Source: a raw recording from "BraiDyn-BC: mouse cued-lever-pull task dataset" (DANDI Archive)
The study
25 water-restricted, head-fixed mice were trained over 15 sessions to pull a lever with the right forelimb within 1 s of a tone and hold it for water. The collection was made to relate cortex-wide activity to movement and to behavioural change during learning.

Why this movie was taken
It is one routine excerpt, not chosen for its content: training day 11, awake male VGluT1-Cre::Ai162 mouse, 190 days old. GCaMP6s in excitatory neurons reports population calcium, not single cells, through intact skull. Left panel: blue-excited fluorescence, fixed contrast. Right panel: blue minus violet dF/F, brighter = more active, against each pixel's 25th percentile in the clip, -4.6% (black) to +26.5% (white); some blood-flow signal remains on vessels. Olfactory bulbs top, visual cortex bottom, left hemisphere left. 199 frames, 0-59.4 s, about 0.3 s each (9 raw frames averaged), so fast events blur. Scale not recorded. Tones (0.2 s): successful pull 29.4 s (water 29.7 s); too short a pull 22.3, 48.8 s; missed 3.8, 8.5, 13.1, 17.7, 35.6, 40.5, 44.8, 52.7, 57.1 s. Lever pulled 22.4, 25.3, 29.6-30.0, 30.9, 31.7, 49.1 s. Licks 8.7, 22.6, 29.7-30.0, 49.1 s. Load-sensor body movement was highest at 12-14 s.

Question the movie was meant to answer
Where and when does dorsal cortical activity change, if at all, around tones, pulls, licks, water and body movement?

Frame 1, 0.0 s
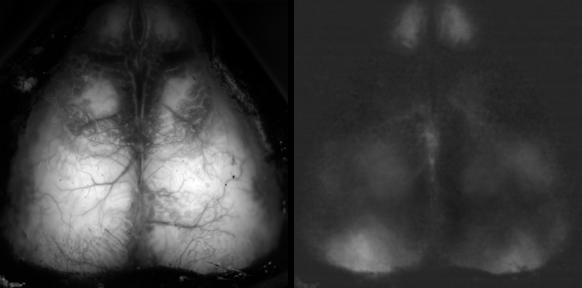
Excitatory neurons across both dorsal hemispheres of this awake mouse carry GCaMP6s, which brightens when spiking lets calcium into them. Seen through skull, each patch pools many cell bodies, dendrites and axons, so it reports regional activity, delayed and smoothed by the indicator's slow decay. In such mice, sensory areas receive thalamic input, frontal and motor areas help prepare and drive movement, and callosal axons couple the hemispheres. The task should engage several of these: a tone to detect, a right-forelimb pull (mainly controlled by left motor cortex), then licking and water. Misses test whether a tone alone recruits cortex, and untimed movement tests how much is simply arousal or body motion.

No tone or pull has yet occurred, but the cortex is not uniformly quiet. Posterior cortex, in the visual region, is the most active part on both sides, more extensively on the left, and both olfactory bulbs are raised, possibly with sniffing. Patches over the probable somatosensory cortex are only faintly elevated, and frontal motor cortex sits near its baseline. This looks like spontaneous activity, though an unseen visual input could contribute. The narrow midline streak follows the sagittal sinus, so it is probably residual blood signal rather than neuronal firing.

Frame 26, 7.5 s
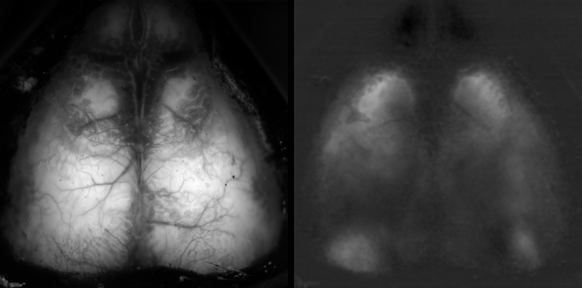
Excitatory populations cycle through several large-scale states without any lever pull or lick, so much of this activity is internally driven or tied to unrecorded movement. Frontal and lateral cortex rise first on both sides, to about 10% by 1.8-2.1 s; probable somatosensory cortex and the olfactory bulbs peak at 2.4 s as frontal cortex drops away. By about 3.6 s, anterolateral frontal cortex is active again bilaterally and visual cortex has dropped below baseline. That frontal rise is essentially in place when the missed 3.8 s tone arrives, so the tone cannot readily explain it. Frontal cortex lapses by 4.5 s and recovers by 5.1 s. By 5.7-6.0 s nearly the whole dorsal cortex is active, visual cortex most strongly, with the bulbs near baseline. This state fades by 6.6 s, leaving frontal cortex active through 7.5 s, before the next tone.

The near-mirror frontal patches suggest shared thalamic or neuromodulatory drive plus callosal coupling, rather than a command for the right forelimb. Visual activity is less symmetric, now stronger on the left. The bulbs are low during the later frontal rises but not during the first, perhaps reflecting changing sniffing or arousal, though residual blood signal could contribute. The midline streak has faded and at times darkened along the vessels, supporting its vascular origin.

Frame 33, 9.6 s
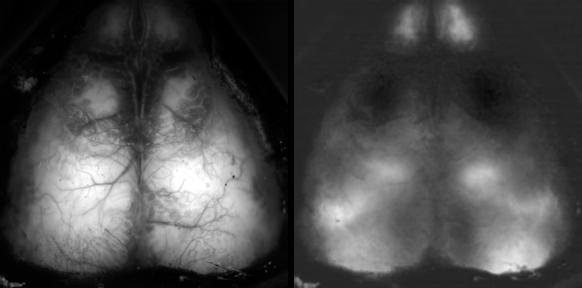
Excitatory activity shifts from frontal to sensory cortex, through a brief lull. The frontal patches collapse within about 0.6 s, so that by 8.1 s most of the dorsal cortex is at or below baseline. They flicker back weakly at 8.4 s, about when the missed 8.5 s tone sounds, while probable limb and trunk somatosensory cortex stays at baseline. That cortex jumps to about 10% at 8.7 s, as the mouse licks, and reaches 16% by 9.3-9.6 s, with posterolateral and visual cortex also strong on both sides. The olfactory bulbs climb more slowly, and frontal cortex sinks below baseline by 9.6 s.

The spread is too broad for a purely auditory response. The lick is the nearer event, so licking, with sniffing, whisking or arousal, probably drives it, but a tone effect 0.2 s earlier cannot be excluded at this sampling. A similar somatosensory and bulb rise occurred at 2.4 s with no tone or lick, so this may be a recurring state. The sinus streak flashes with the lick at 8.7 s, is weaker at 9.0 s and merges with its surroundings by 9.3 s. The brain shows no measurable sideways shift then, so a venous change or slight up-and-down motion is more likely than lateral brain movement.

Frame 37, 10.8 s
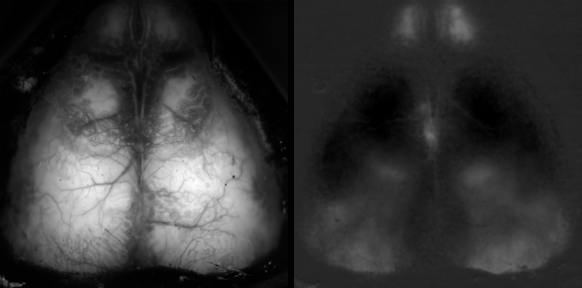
The broad sensory state is winding down with no new tone, lick or pull, so excitatory firing there has probably fallen and the cells are clearing calcium. Probable limb and trunk somatosensory cortex, posterolateral cortex and visual cortex hold near their peak until 9.9 s, drop clearly by 10.2 s, and are only faintly raised at 10.8 s. GCaMP6s decays slowly, so firing probably fell earlier than the signal did. The near-simultaneous fade in both hemispheres suggests loss of a shared drive, such as arousal or whisking. The olfactory bulbs peak last, at 9.9 s, then fall alongside cortex but less completely, keeping about half of their peak at 10.8 s. Their drive is therefore partly shared with sensory cortex and partly separate.

Frontal motor cortex flickers back slightly above baseline at 10.2 s, then falls well below it by 10.8 s, with the low zone reaching lateral cortex. That may be reduced firing, though imperfect blood correction could deepen it. The midline sinus signal lasts from 9.9 s onward while cortex fades, which fits a delayed vascular response better than brief motion.

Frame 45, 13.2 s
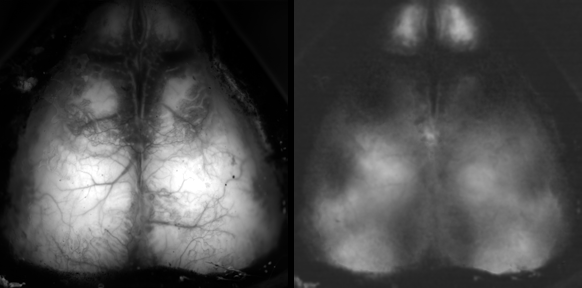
Excitatory populations in sensory cortex switch on together as the mouse enters its strongest body movement, with no pull or lick. By 11.7 s the frontal low is shrinking, while left posterolateral cortex and right visual cortex are locally active. Medial frontal cortex, probably secondary motor, then rises modestly on both sides by 12.0-12.3 s as probable limb and trunk somatosensory cortex falls below baseline. By 12.9 s that somatosensory cortex has jumped, and at 13.2 s it is stronger still, more so on the left, with lateral and visual cortex raised.

The surge begins before the missed 13.1 s tone, so the tone did not start it. Touch and proprioceptive feedback from moving limbs and trunk, plus arousal, probably drive it; the brief frontal rise could reflect movement preparation, but one sequence cannot show this. The regional pattern argues against brain motion alone. The bulbs stay high throughout the frontal rise, weakening the earlier suggestion that the two alternate.

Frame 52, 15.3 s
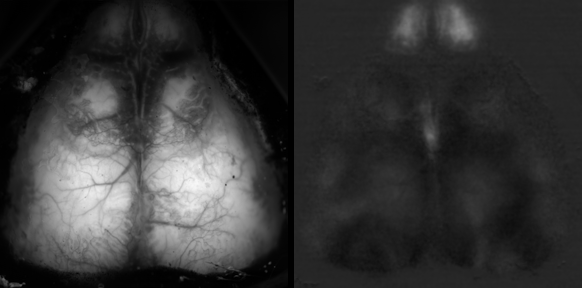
Excitatory populations in sensory cortex sustain the movement-linked state, then shut down together within about 0.9 s. Probable limb and trunk somatosensory cortex, posterolateral cortex and visual cortex stay strong through 14.4 s; the left somatosensory area leads, but the right nearly catches up. With no pull or lick, this fits bilateral body feedback plus arousal better than a right-forelimb command. The missed 13.1 s tone adds no distinct step, though a small response could be hidden.

As sensory cortex peaks, anterolateral frontal cortex falls slightly below baseline on both sides, then recovers as sensory cortex fades. That could be reduced frontal firing or imperfect blood correction.

The fall starts after 14.4 s, just after the strongest movement, consistent with lost drive and indicator decay. By 15.3 s visual cortex is below baseline. The bulbs lose a little under half of their signal while sensory cortex loses nearly all, again partly independent. The sinus signal weakens more slowly than the cortex beside it and so stands out, repeating its late, probably vascular, timing near 10.8 s.

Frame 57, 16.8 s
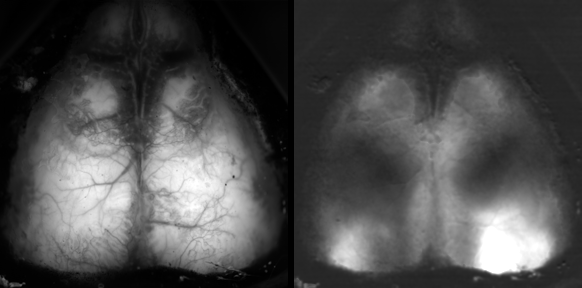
After the movement-linked state, excitatory cortex reorganises into nearly the opposite pattern, with no pull, lick or new tone. Probable limb and trunk somatosensory cortex sinks well below baseline on both sides by 15.9 s, while frontal motor cortex and then medial cortex, including probable retrosplenial cortex, rise through 16.5 s. This bilateral pattern fits a shared internal or arousal-state shift after movement; continuing blood-flow changes could deepen the somatosensory low.

Visual cortex begins recovering by 15.9 s, dips partly on the left at 16.5 s, then surges within about 0.3 s, far more on the right, where the display saturates. Its speed and regional confinement favour synchronous population firing over slow blood flow. An unseen visual input or spontaneous event could cause it; the 17.7 s tone cannot.

The bulbs fade as frontal cortex rises, but the 12 s exception shows that this opposition is not fixed. The sinus streak fades too.

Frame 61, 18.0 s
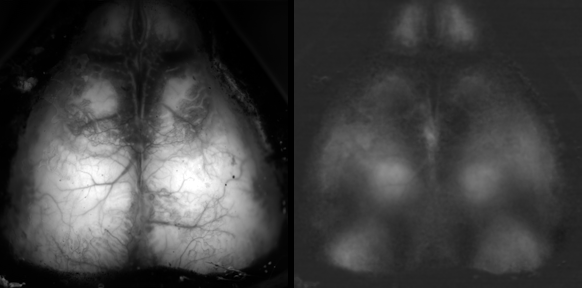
The visual burst proves brief: excitatory firing there probably stopped almost at once, because the right-sided signal drops sharply by 17.1 s and is nearly gone by 17.4 s, when left visual cortex dips partly below baseline. Frontal cortex stays active through this collapse, so the two regions are not locked together.

By 17.7 s most of the dorsal cortex rises together, with somatosensory cortex leaving its low and visual cortex reactivating, now nearly symmetrically. By 18.0 s this narrows to paired patches in probable hindlimb and trunk somatosensory cortex, plus lateral and visual cortex, while frontal cortex fades. The missed tone sounds at 17.7 s, within the time blur of the broad rise, so a tone-evoked arousal or body reaction is possible. The sequence resembles that after the 8.5 s tone, here without a lick, but similar states arose without tones. The bulbs were already brightening by 17.4 s, so the tone did not start everything. The sinus signal also returns.

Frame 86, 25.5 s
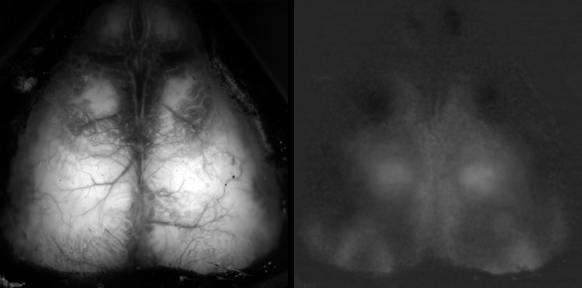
Excitatory cortex repeats its post-movement sequence, then re-enters the sensory state around the short pull. By 19.2 s probable limb and trunk somatosensory cortex has sunk below baseline on both sides. Visual and medial cortex, including probable retrosplenial, surge briefly and nearly symmetrically at 19.8 s; frontal motor cortex follows, high at 20.1-20.7 s, and visual cortex surges again by 21.6 s, saturating the display on the left. This precedes the 22.3 s tone, so it is spontaneous or driven by something unrecorded. Fine vessel edges suggest slight brain motion, too little to explain the broad surge. The earlier burst favoured the right, so neither side consistently leads.

At 22.5 s, with the pull and lick, the midline sinus flashes, as at the 8.7 s lick, and somatosensory and lateral cortex rise on both sides, peaking near 12% by 22.8-23.1 s as the bulbs brighten and visual cortex stays low. The left patch is somewhat stronger toward probable forelimb cortex (14% against 10%), but the bilateral pattern resembles unpulled episodes, suggesting mostly body feedback and arousal. By 24.0-24.3 s most cortex is below baseline, except anterolateral frontal areas. At 25.5 s, just after an untimed pull, paired somatosensory patches and medial cortex are modestly raised, without clear left dominance, while anterolateral frontal cortex and the bulbs are low.

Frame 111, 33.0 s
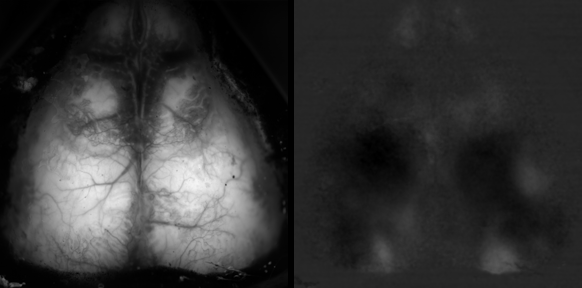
The rewarded trial coincides with a dorsal cortex-wide excitatory surge, on top of the familiar spontaneous cycle. First, the somatosensory patches after the untimed 25.3 s pull peak at 25.8 s at only about 9%, with little bulb activity and no sinus flash. Frontal motor cortex is then moderately active on both sides at 26.7 s and visual cortex at 27.9 s, with no pull or lick. When the successful tone sounds at 29.4 s, frontal cortex is barely raised, probable limb and trunk somatosensory cortex is well below baseline, and the bulbs are low.

At 29.7 s, as the mouse pulls, licks and gets water, the sinus flashes and lateral cortex, perhaps mouth, whisker or forelimb somatosensory areas, leads a broad bilateral rise. Frontal cortex peaks at 30.0 s at only 8%, somatosensory cortex at 30.6 s at 16%, and the bulbs last, at 31.2 s. Forelimb and orofacial feedback, reward-related arousal and sniffing probably combine; this sampling cannot separate them. The surge is no larger overall than the one after the unrewarded 8.7 s lick, so it shows no clear added effect of water. Near-symmetry argues against a purely right-forelimb signal.

By 31.8 s the surge has largely faded and frontal cortex is below baseline, despite the 30.9 s pull, so lever movement alone does not sustain it. The bulbs outlast cortex, and by 33.0 s somatosensory cortex has sunk again, repeating the rebound low.

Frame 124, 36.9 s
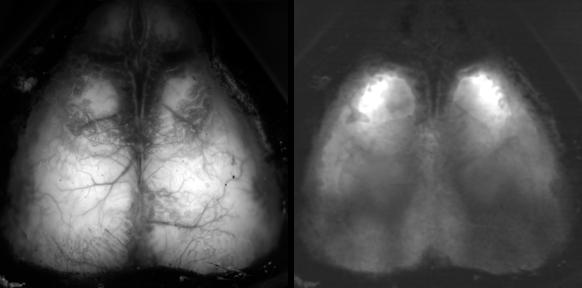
Excitatory cortex moves from the post-movement low into a strong, bilateral frontal state, with no pull or lick. Probable retrosplenial cortex brightens briefly at 33.3 s; medial frontal cortex rises with it and strengthens through 34.8 s, while the somatosensory lows gradually shrink and the bulbs fall below baseline. This repeats the earlier rebound sequence and starts well before the missed 35.6 s tone.

Activity has already spread into lateral cortex by 35.1-35.4 s, so the tone did not start that spread either. Visual cortex rises bilaterally at 36.3 s and then weakens, more on the right, and at 36.9 s anterolateral frontal cortex leaps from about 10% to 26%, saturating the display on both sides. That area may include anterolateral motor cortex, a face and mouth motor field active around licking in other mouse work (PMC10255067). The tone could have boosted this late surge, but it comes 1.3 s later, and earlier missed tones were not followed by one. Intense frontal firing is therefore not sufficient for a pull or lick. The sharp edges of the frontal patches follow overlying vessels or bone, so they do not mark area borders.

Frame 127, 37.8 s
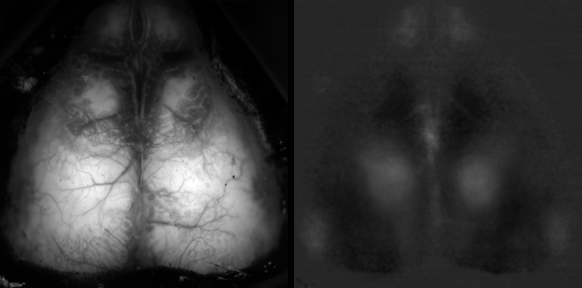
Excitatory cortex leaves the frontal state almost at once: anterolateral frontal cortex falls from saturating the display to below baseline on both sides in 0.9 s, with no tone, pull or lick. A drop this fast, given GCaMP6s's slow decay, suggests that firing stopped abruptly and synchronously around 36.9-37.2 s, perhaps with a blood-flow dip speeding the fall. Medial frontal areas lead and the anterolateral rim fades last. Probable retrosplenial cortex fades too, and visual cortex sinks below baseline.

Probable hindlimb and trunk somatosensory cortex lags this collapse. It is already active at 36.9 s, gains slightly by 37.2 s, mainly on the right, and loses nearly half by 37.8 s, so its paired patches stand out mostly because surrounding cortex falls further. The bulbs brighten slightly with them. This is a weak version of the frontal-to-sensory switch near 8-9 s and suggests a shared state change, perhaps sniffing or a small posture shift. Faint paired posterolateral patches at 37.8 s, possibly auditory or temporal cortex, arise 2.2 s after the last tone, too late for a simple sound response. The midline sinus signal stands out as cortex fades, again probably vascular.

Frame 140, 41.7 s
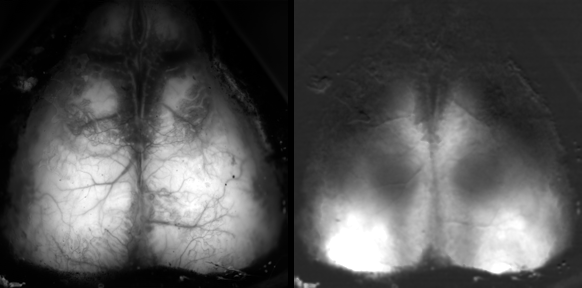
Excitatory cortex passes through several brief states and ends in a posterior and medial surge, without a pull or lick. By 38.4 s visual cortex is modestly raised on both sides while frontal cortex is below baseline. This reverses by 39.0 s, and at 39.6 s activity is confined mainly to paired anterolateral frontal strips, with the bulbs now low.

A broad, moderate rise, strongest in probable retrosplenial cortex, is present at 40.5 s, essentially as the missed tone sounds, so the tone is unlikely to have caused it. By 41.1 s this has faded, leaving anterolateral frontal cortex and left lateral cortex, perhaps forelimb or face areas, weakly active.

Visual cortex then surges on both sides by 41.7 s, saturating more area on the left, together with medial frontal and probable retrosplenial cortex. Probable limb and trunk somatosensory cortex rises far less. Arriving about 1.2 s after the tone, this resembles earlier bursts that preceded tones, so it is probably internally driven, though a delayed arousal response remains possible. Vessel edges suggest slight brain motion, too little to explain the surge.

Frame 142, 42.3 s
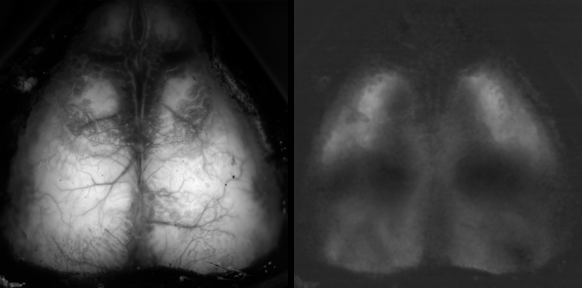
Excitatory activity flips from posterior and medial cortex to anterolateral frontal cortex within about 0.6 s, with no tone, pull or lick. The visual surge has already lost about half its strength by 42.0 s, and by 42.3 s visual cortex is only faintly raised on both sides. Medial frontal and probable retrosplenial cortex fade with it. So quick a loss, despite GCaMP6s's slow decay, suggests a short, synchronous burst that ended around 41.7 s, as with the earlier right-sided burst.

Anterolateral frontal cortex begins rising weakly at 42.0 s and is clearly active by 42.3 s, in paired bands that reach back into lateral cortex, perhaps its forelimb and face areas. The same strips were active at 39.6 s, so this is probably a recurring internal state, though unrecorded facial movement could also drive it. The near-symmetry argues against a right-forelimb command. Probable limb and trunk somatosensory cortex falls back to baseline, and the bulbs stay low, giving little sign of strong body feedback.

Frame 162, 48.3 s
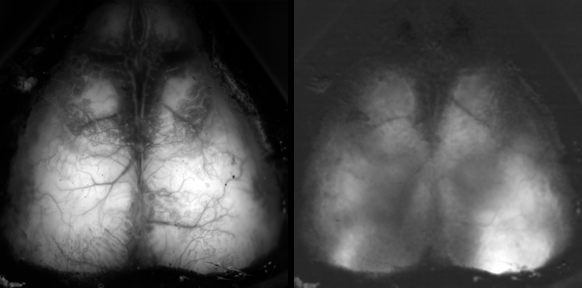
Excitatory cortex runs from a frontal peak through a near-global low into a second frontal, lateral and then posterior surge, without a pull or lick. The anterolateral frontal bands strengthen to about 19% at 42.9 s, then fade from 43.2 s as the bulbs switch on. By 44.1 s frontal, lateral and visual cortex are below baseline, suggesting a widespread fall in firing, perhaps deepened by imperfect blood correction. Paired probable limb and trunk somatosensory patches rise weakly at 45.0 s, after the missed 44.8 s tone, but the right one was already faintly visible before it, so any tone effect is small. Visual cortex, mainly right, and probable retrosplenial cortex rise briefly at 45.6 s.

The bulbs fade as frontal cortex rises at 46.2 s and peaks near 17% at 46.5 s; lateral cortex, perhaps whisker or face areas, and medial frontal cortex peak at 47.1 s, all on both sides. These are declining when right visual cortex leaps from 2% at 48.0 s to 23% at 48.3 s, together with posterolateral cortex and with a smaller left counterpart. A jump within one sample while lateral cortex fades looks more like a separate activation than a slow spreading wave, though a fast wave could be missed. It precedes the 48.8 s tone, so the coming short-pull trial begins from an already active cortex.

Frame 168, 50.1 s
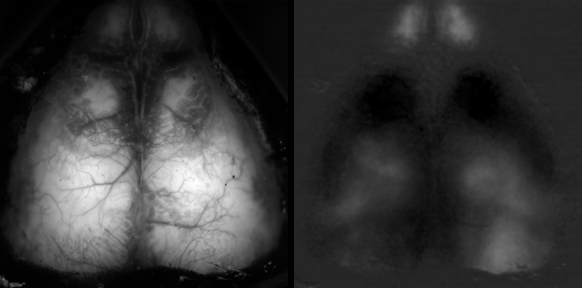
Excitatory cortex switches from the frontal and posterior state into the sensory state around the short pull. The right visual and posterolateral surge is already fading by 48.6 s, before the tone, and frontal cortex weakens by 48.9 s, so the tone did not start this decline.

By 49.2 s, with the 49.1 s pull and lick, visual cortex reactivates on both sides and probable limb and trunk somatosensory cortex doubles, to about 11%. By 49.5 s that somatosensory cortex forms clear paired patches and the bulbs switch on. Body and orofacial feedback, sniffing and arousal probably combine. The patches show no left dominance, again giving little sign of a signal specific to the right forelimb.

Frontal cortex then falls deeply below baseline by 50.1 s, as after the rewarded trial, so this low does not require water. Left visual cortex fades before right. The midline sinus flashes at 49.2 s only. Equally strong flashes came with the licks at 8.7, 22.6 and 29.7 s, the first without a pull, and none with the pulls that lacked licks. Licking or the effort around it therefore probably changes venous signal or moves the brain slightly along the line of view.

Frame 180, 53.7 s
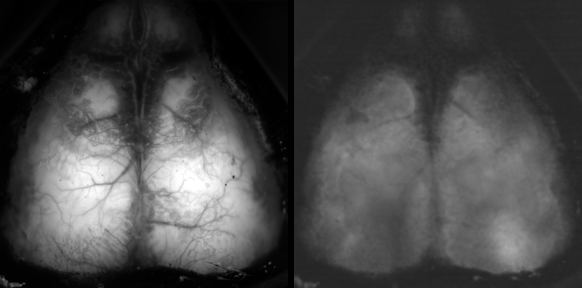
Excitatory cortex passes through a near-global low and the familiar medial rebound into a right visual burst, then a cortex-wide rise, with no pull or lick. The frontal low spreads into lateral cortex by 50.7 s and somatosensory activity fades; at 51.3 s nearly all dorsal cortex is below baseline. The bulbs decline last. By 51.9 s medial frontal and probable retrosplenial cortex rise on both sides around paired somatosensory lows, repeating the post-movement sequence without reward.

A compact population in right visual cortex, near its front edge, activates by 52.5 s, before the missed 52.7 s tone. By 53.1 s activity is stronger and extends backward and sideways, as a local travelling wave might, with only a faint left counterpart.

Between 53.1 and 53.7 s somatosensory, frontal and lateral cortex rise together as the burst weakens. A delayed tone-evoked arousal response is possible, but a similar broad rise at 40.5 s essentially coincided with its tone, so spontaneous recruitment remains plausible.

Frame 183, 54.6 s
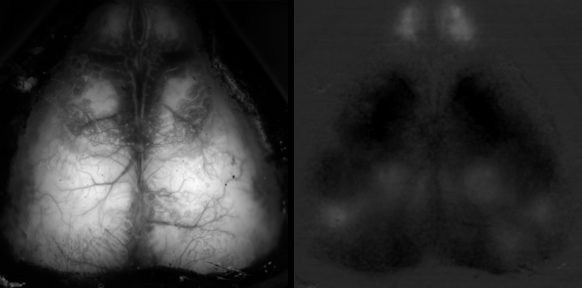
Excitatory cortex collapses from the broad rise into the familiar sensory pattern, then into a near-global low, with no new tone, pull or lick. By 54.0 s frontal cortex is fading while paired patches in probable hindlimb and trunk somatosensory cortex, plus posterolateral cortex, stand out and the bulbs switch on. The right visual population stays strong at 54.0 s before fading, so this burst outlasts the earlier right-sided one.

By 54.3 s frontal cortex is below baseline, and by 54.6 s the low covers most of cortex, leaving only faint patches. Near-simultaneous bilateral loss suggests withdrawal of a shared drive, perhaps deepened by imperfect blood correction. The bulbs stay high, probably with separate sniff-related input.

The broad-rise-then-patches sequence matches 17.7-18.0 s, but here the tone came about 0.7 s before the broad rise began, so tone timing does not set it. The posterolateral patches again appear over 1 s after a tone, too late for a simple sound response.

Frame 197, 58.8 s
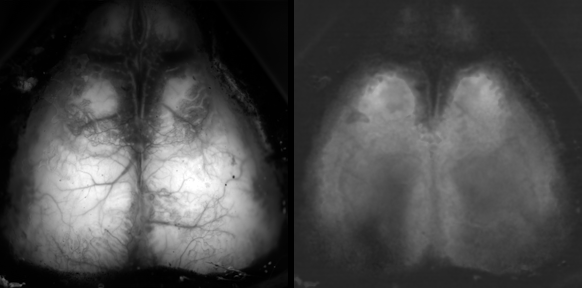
Excitatory cortex runs through another full state cycle and ends in a second cortex-wide rise, with no pull or lick. By 55.2 s the frontal low has lifted and the bulbs are fading. At 55.5 s anterolateral frontal cortex and right visual cortex are active, with medial cortex modestly raised. Paired frontal bands strengthen to about 14% by 56.1 s, as the visual activity shifts to a compact population on the left. By 56.7 s frontal activity has weakened and probable limb and trunk somatosensory cortex has joined, more on the right. This broad rise precedes the missed 57.1 s tone and has collapsed by 57.3 s, leaving right somatosensory and lateral patches. The lateral patch could include a tone response, but it may be a remnant of the broad rise.

After a lull at 58.2 s, frontal and medial cortex rise first, at 58.5 s, and lateral and somatosensory cortex join by 58.8 s, while visual cortex scarcely takes part. Coming 1.4-1.7 s after the tone, this is probably another spontaneous recruitment, though delayed arousal is possible; sharp vessel edges suggest some blood or motion contribution.

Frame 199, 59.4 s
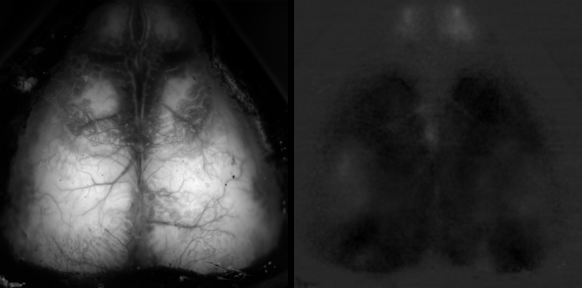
Excitatory cortex drops out of its second cortex-wide rise into another near-global low within 0.6 s, with no new tone, pull or lick. By 59.1 s frontal, medial and lateral cortex have fallen close to baseline on both sides as the olfactory bulbs brighten slightly. By 59.4 s nearly all dorsal cortex is below baseline, deepest in frontal and visual cortex, with only a faint left lateral remnant. Firing probably stopped together when a shared drive was withdrawn; as in the fast falls after 36.9 and 41.7 s, blood-flow or motion signal may add to it. The bulbs stay weakly raised, again partly independent. Clear paired somatosensory patches do not follow this time, so that step is not obligatory. The small midline signal is probably vascular.

Across the clip, every lick is accompanied by bilateral somatosensory and bulb activity, while pulls without licks bring little or none, and strong body movement gives the same pattern without either. Missed tones have no consistent effect, and one rewarded trial cannot isolate water. Spontaneous state cycling dominates.

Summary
Excitatory populations across dorsal cortex cycle through a few mostly bilateral states every few seconds, reported as pooled, slowly decaying GCaMP6s calcium. Near-mirror patterns suggest shared thalamic, neuromodulatory or callosal drive. In the sensory state, probable limb and trunk somatosensory cortex, often posterolateral and visual cortex, and the olfactory bulbs are active while anterolateral frontal cortex usually goes low. It appears spontaneously (2.4 s), with a lick alone (8.7-9.9 s), during the strongest body movement (12.9-14.4 s), and with pulls plus licks (23.1, 30.6, 49.5 s). It ends within about a second, often followed by a somatosensory low with frontal, medial and probable retrosplenial activity (15.9-16.5, 33.3-34.8, 51.9 s). Frontal cortex peaks without a pull or lick at 36.9 s (26%) and 42.9 s (19%). Visual bursts, often lopsided, occur at 16.8, 21.6, 41.7, 48.3 and 53.1 s. Near-global lows (24.0, 44.1, 51.0, 54.6, 59.4 s) separate some states; baseline is each site's 25th percentile, so a low is not silence.

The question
Partly answered. All four lick episodes, one without a pull, bring a bilateral somatosensory rise within about 0.3 s, which peaks at 13-16%, with the bulbs following. The pull-only event at 25.3 s gives about 9% with little bulb signal, and those at 30.9 and 31.7 s come as activity fades. In this mouse's day 8 session, seven of eight lick episodes brought a clear somatosensory rise, and missed tones without licks did not. Body movement gives the same pattern without a lick (somatosensory and body movement in 2 s bins, r about 0.7), so feedback and arousal are likely contributors. The rewarded surge is no larger overall than the one after the unrewarded 8.7 s lick. No consistent left motor signal appears. Missed tones have no consistent effect; changes often precede them (3.6, 12.6, 40.2, 52.5 s). Frontal activity alone does not predict a pull. Lick, pull, water and arousal cannot be fully separated with one rewarded trial at 0.3 s sampling.

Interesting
1. The bulbs are dimmer when frontal cortex is high in this clip (r -0.40), but not in this mouse's day 8 clip (r about 0.06), and the relation reverses at rest before training (r +0.51). Opposition is therefore a feature of this period, not a fixed rule. Sniffing or arousal could drive it; record breathing and pupil, or block the nostrils.

2. Visual bursts change side: mainly right at 16.8, 48.3 and 53.1 s, larger on the left at 21.6 and 41.7 s. Left-right correlation is lower in visual cortex (0.78) than in somatosensory or frontal cortex (0.96-0.99). They could be local waves, eye-movement signals or unseen visual input. Confident of the asymmetry, unsure of propagation; test with eye tracking, darkness and full-rate frames.

3. Somatosensory cortex repeatedly sinks below baseline as medial cortex rises. The lows also appear in the uncorrected blue-excited fluorescence, so the correction does not create them, though it deepens some (29.4 s). Post-movement suppression is plausible but unproven; compare electrode recordings and calcium-insensitive GFP mice.

4. The midline sinus flashes with every lick and with no other event (8.7, 22.5, 29.7, 49.2 s). No comparable sideways brain shift accompanies it, so a venous change or motion along the line of view is likely. Part of the first, diffuse cortical rise at a lick could share this origin; violet-only traces and a calcium-insensitive control would tell.

